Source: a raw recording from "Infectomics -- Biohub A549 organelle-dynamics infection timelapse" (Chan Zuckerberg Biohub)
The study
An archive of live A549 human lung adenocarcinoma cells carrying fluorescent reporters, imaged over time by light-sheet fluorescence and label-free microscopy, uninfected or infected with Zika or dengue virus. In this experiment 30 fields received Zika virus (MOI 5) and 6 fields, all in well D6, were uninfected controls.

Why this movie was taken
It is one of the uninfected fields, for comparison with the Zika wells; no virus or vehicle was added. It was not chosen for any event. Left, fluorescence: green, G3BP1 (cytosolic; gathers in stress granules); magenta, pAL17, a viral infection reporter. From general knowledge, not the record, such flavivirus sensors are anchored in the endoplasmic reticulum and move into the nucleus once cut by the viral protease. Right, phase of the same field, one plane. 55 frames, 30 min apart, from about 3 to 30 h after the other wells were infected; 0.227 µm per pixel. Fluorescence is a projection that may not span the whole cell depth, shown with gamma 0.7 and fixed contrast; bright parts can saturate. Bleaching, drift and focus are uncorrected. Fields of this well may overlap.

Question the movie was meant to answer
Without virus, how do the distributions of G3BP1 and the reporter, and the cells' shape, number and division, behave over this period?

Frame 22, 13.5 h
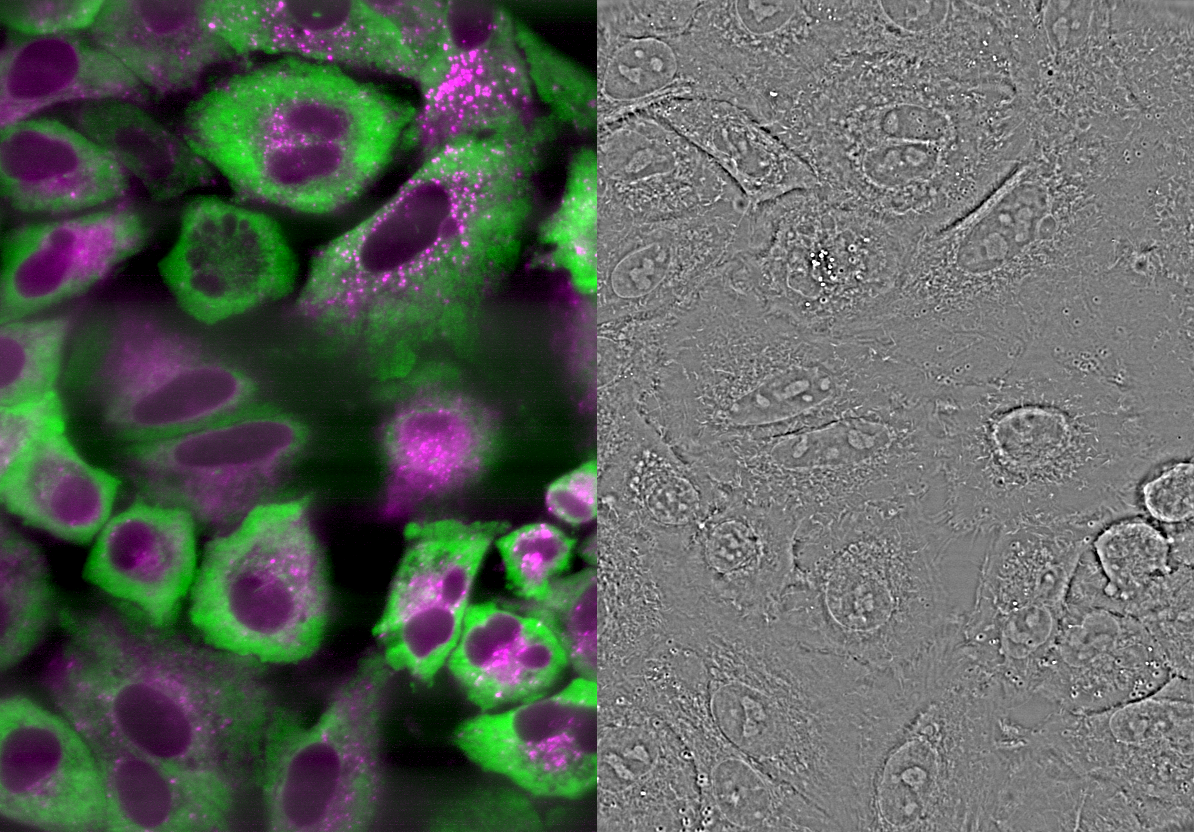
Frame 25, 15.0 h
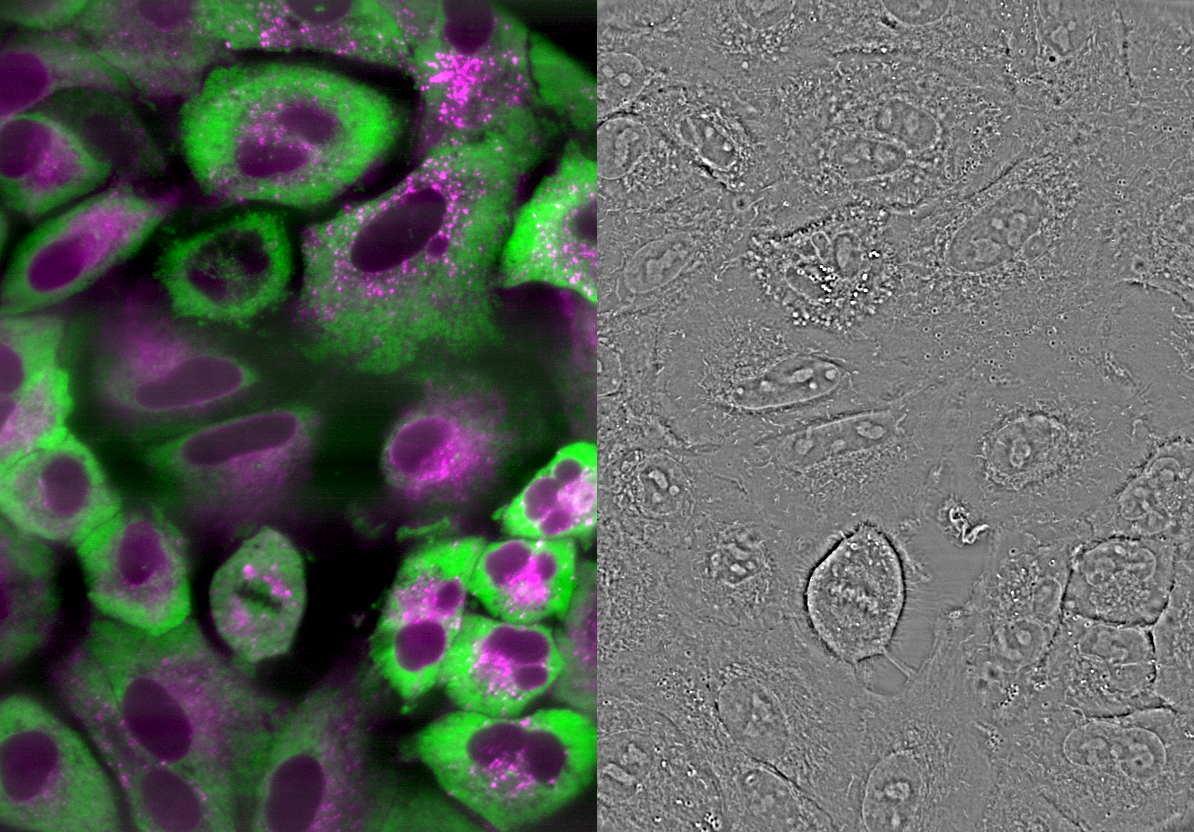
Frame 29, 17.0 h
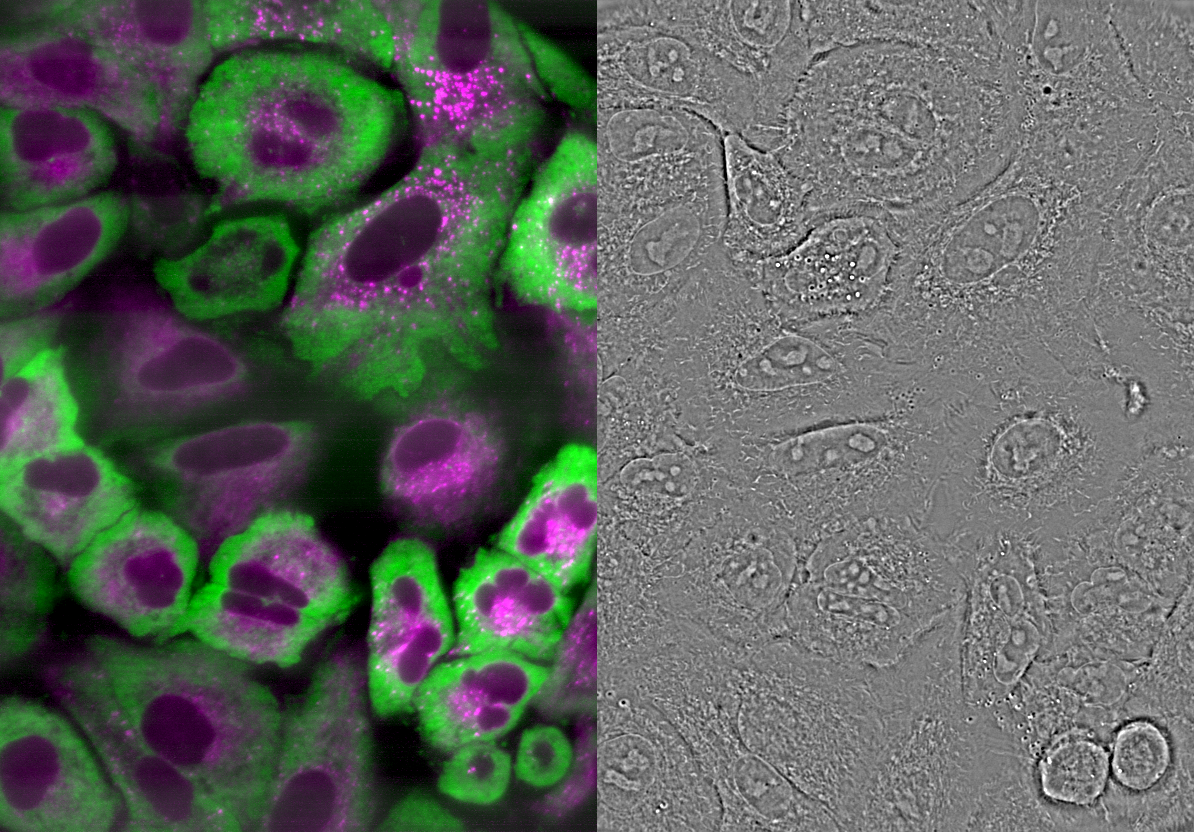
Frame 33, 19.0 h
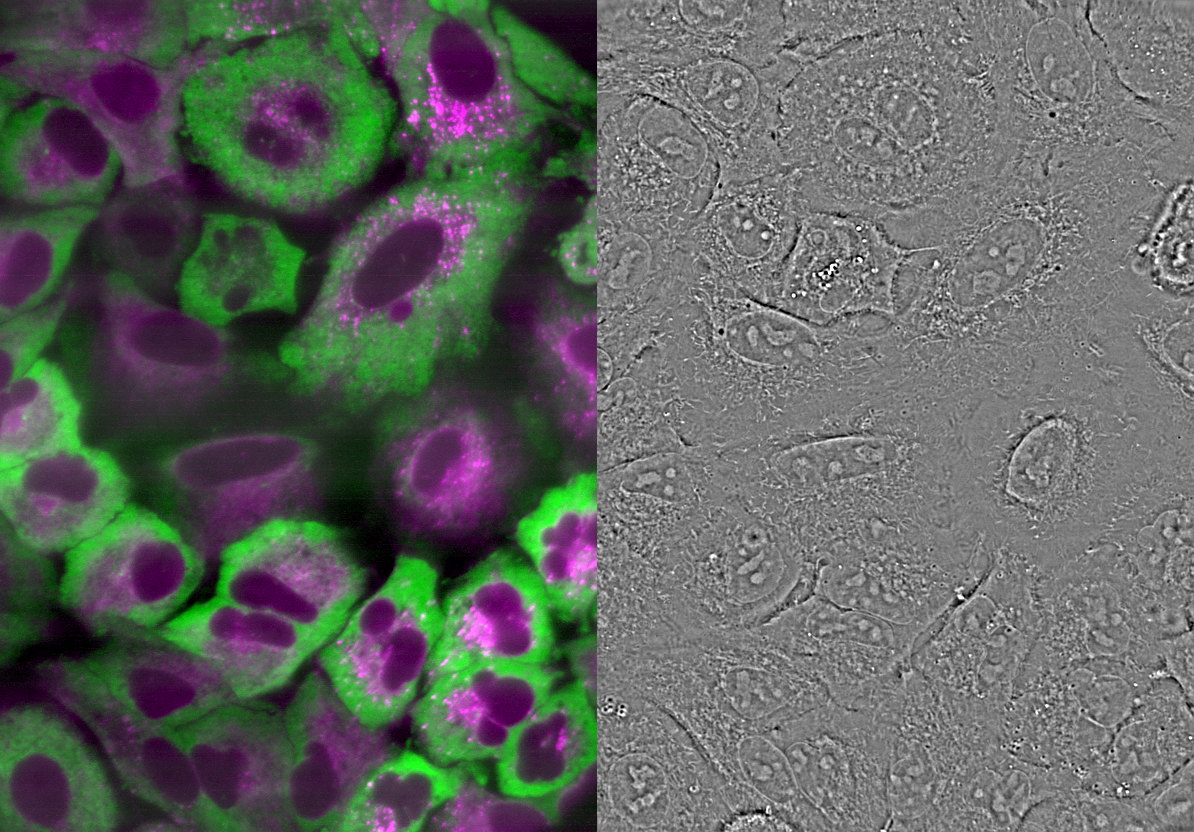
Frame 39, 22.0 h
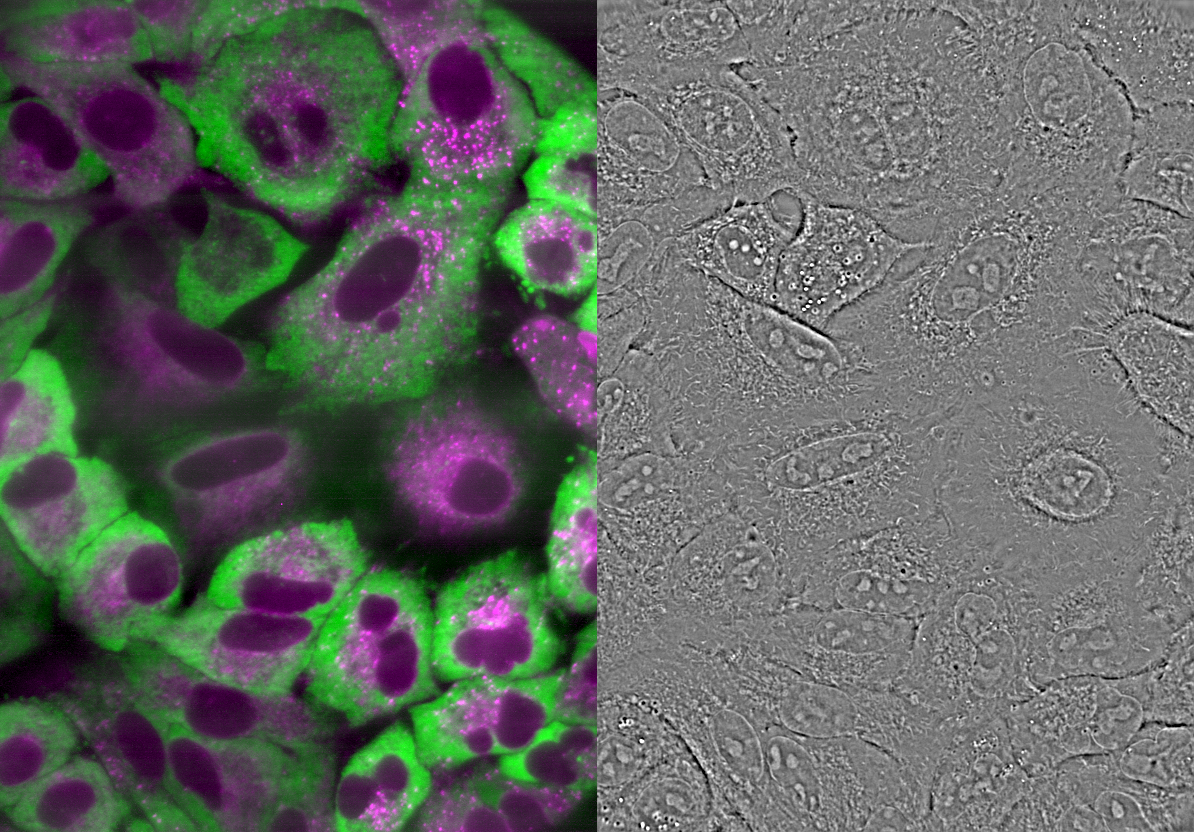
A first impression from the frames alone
New nuclei form as rings around a reporter-filled core, and one seems to keep its hole for about two hours. At 17.0 h a round daughter shows a dark ring around a G3BP1-containing centre. At 17.5-19.0 h a daughter nucleus there still has a bright pAL17 pocket inside its dark profile. The 9.5 h and 23.5 h newborn nuclei also look like dark rings or patches with pAL17 in the middle. Chromosome sets can be ring-like around the spindle axis, and doughnut-shaped nuclei of mitotic origin are known in other cells. Here the lasting hole could explain some nuclei that the notes call lobed or indented. It would also put ER or organelle-bound pAL17 inside the nuclear outline without any protease cleavage, a possible false positive for infection scoring. A deep dimple seen from above would look the same in projection.

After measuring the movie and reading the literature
A newborn nucleus keeps a cytoplasmic island for hours
In about 2 of 32 newborn daughter cells, a small pocket of cell fluid looked enclosed by the re-formed nucleus for hours, but the flattened images cannot tell a true hole from a deep fold, and most lobed nuclei formed without such an island.

The decisive test, z-sections through the nucleus, cannot be run here, and a projection alone can make a dimple look like a hole.

After division each chromosome set is rewrapped near a spindle pole. The reader proposed that newborn A549 nuclei form as rings around a reporter-filled core, that one keeps its hole, and that this may explain lobed nuclei and mislead infection scoring.

The starting point is wrong. At 17.0 h neither daughter has a G3BP1 core; G3BP1 rises outward from the centre. The 9.5 h nucleus is an off-centre patch. The 23.5 h daughters are C- or ring-like, but solid by 24.0 h.

The lasting feature is real in projection. At 17.5 h one daughter nucleus is C-shaped around cytoplasm with pAL17 puncta. From 18.0 to 21.5 h, in 8 of 8 frames, a separate island lies within the outline, though its contrast over the bridge falls to 2.6 times pixel noise at 20.5 h. It then merges with a cleft, and two lobes follow. pAL17 has largely left by 20.5 h.

I counted about 32 daughters in two uninfected fields. A clear lasting island occurs in 2: this one and one in field 0000, where an open pocket narrows to an island measurable in 33 of 35 frames from 10 to 27 h, weakly separated at first. Fields 0007 and 0006 gave no clear case.

Several results go against the wider reading. At least 8 daughters became lobed without an enclosed island, and in field 0000 lobes came before the island, so holes do not generally explain lobes. The mother nucleus already had an inlet. In Zika field B_6_0001 a nucleus with no division over 12 h made a similar island, so birth is not required. Small G3BP1 dots in interphase nuclei are common.

My reading for these two cells, partly inferred, is that the nucleus re-forms round an organelle-side inlet and keeps it as a deep inlet or fold; a through-hole is possible but less likely. Cause and three-dimensional shape are untested.

The scoring worry is weak for mean intensity: the island adds at most 6%, while infected fields reach nucleus/cytoplasm ratios of 2.4-3.2 at the 95th percentile against 0.8-1.1 uninfected. Spot-based scoring was not tested.

The record has no paper. Toroidal nuclei enclosing cytosol, channels from incomplete envelope reassembly and centrosome spaces in telophase chromatin are in print. What remains is a live record of two cells.

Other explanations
1. Through-hole (toroid), about 25%. For: 8 of 8 separated frames; toroidal nuclei known (PMC10822581). Against: no ring at 17.0 h; island only 0.24-0.39 of the cytosol range, as a partial-depth dimple would give; side opening.
2. Interphase fold or overlapping lobes unrelated to birth, about 20%. For: B_6_0001 island with no division over frames 12-35; common dots and streaks in interphase nuclei. Against: continuity from the newborn pocket in both cells.
3. Granule or inclusion, under 5%: it begins continuous with cytosol.
4. Noise, saturation, drift, splice, under 2%: 8 consecutive frames, moves with the nucleus. Projection is different: it could by itself turn a dimple or overlapping lobes into an apparent hole.
5. Holes explain lobed nuclei: not supported generally. At least 8 daughters became lobed with no enclosed island first (main: the 9.5 h pair, the pair near 13.5 h, one at 28 h; 0000: the frame-14 pair, one at frames 31-36) against 2 with one. In the 0000 case lobes came before the island.
6. False positive for infection: not supported for mean scoring. The island raises mean pAL17 in the outline by at most 6% (16.96 vs 15.96); nucleus/cytoplasm 95th percentiles 0.82-1.07 in 3 uninfected fields, 2.44-3.16 mid and late in 1 infected field. Against this: in the island nucleus pAL17 slightly exceeds its ring at 18.0-18.5 h (17.6 vs 13.5; 16.0 vs 15.0) even without the island. Spot-based scoring untested.

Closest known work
Nearest: PMC10822581 (opened): toroidal nuclei, doughnut-shaped with a void enclosing cytosolic components, a chromosomal-instability marker seen in 80% of cell lines screened (citing Almacellas 2021, not opened). Same: cytosol within the nuclear outline. Differs: an image-scoring tool with no time course in the passages read.
PMC9243388 (opened): review; Fricker 1997 proposed nuclear channels as unresolved invaginations of envelope reassembly; also folds, and donut nuclei in laminopathies.
PMC6468536 (opened): HeLa telophase chromatin with spaces emptied by centrosomes; antibody-stained cells.
PMC4350100 (opened): lobulated nuclei after faulty reassembly in YB-1 knockdown.
PMC8834579 (opened): invaginations in healthy cells, some crossing the nucleus.
PMC5547041 (abstract only): nucleoplasmic reticulum can form in interphase.
Left as new: only a live, 30-min record of 2 A549 cells going from open newborn pocket to lasting projected island.

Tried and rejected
Island detector: recovers the known case but mostly finds dots and streaks; its 63-123 detections per movie are not ring counts. First version failed. Phase-variance mitosis finder dominated by texture. First bridge measure jumped to cytosol (main frames 39, 41; 0000 frames 28, 34, 38), those values discarded; 0000 was re-measured frame by frame. My crop for a 13.0 h division at the left missed the daughters, so it is not in the count. Daughter counts are by eye, unblinded and approximate. One search was refused at the limit.

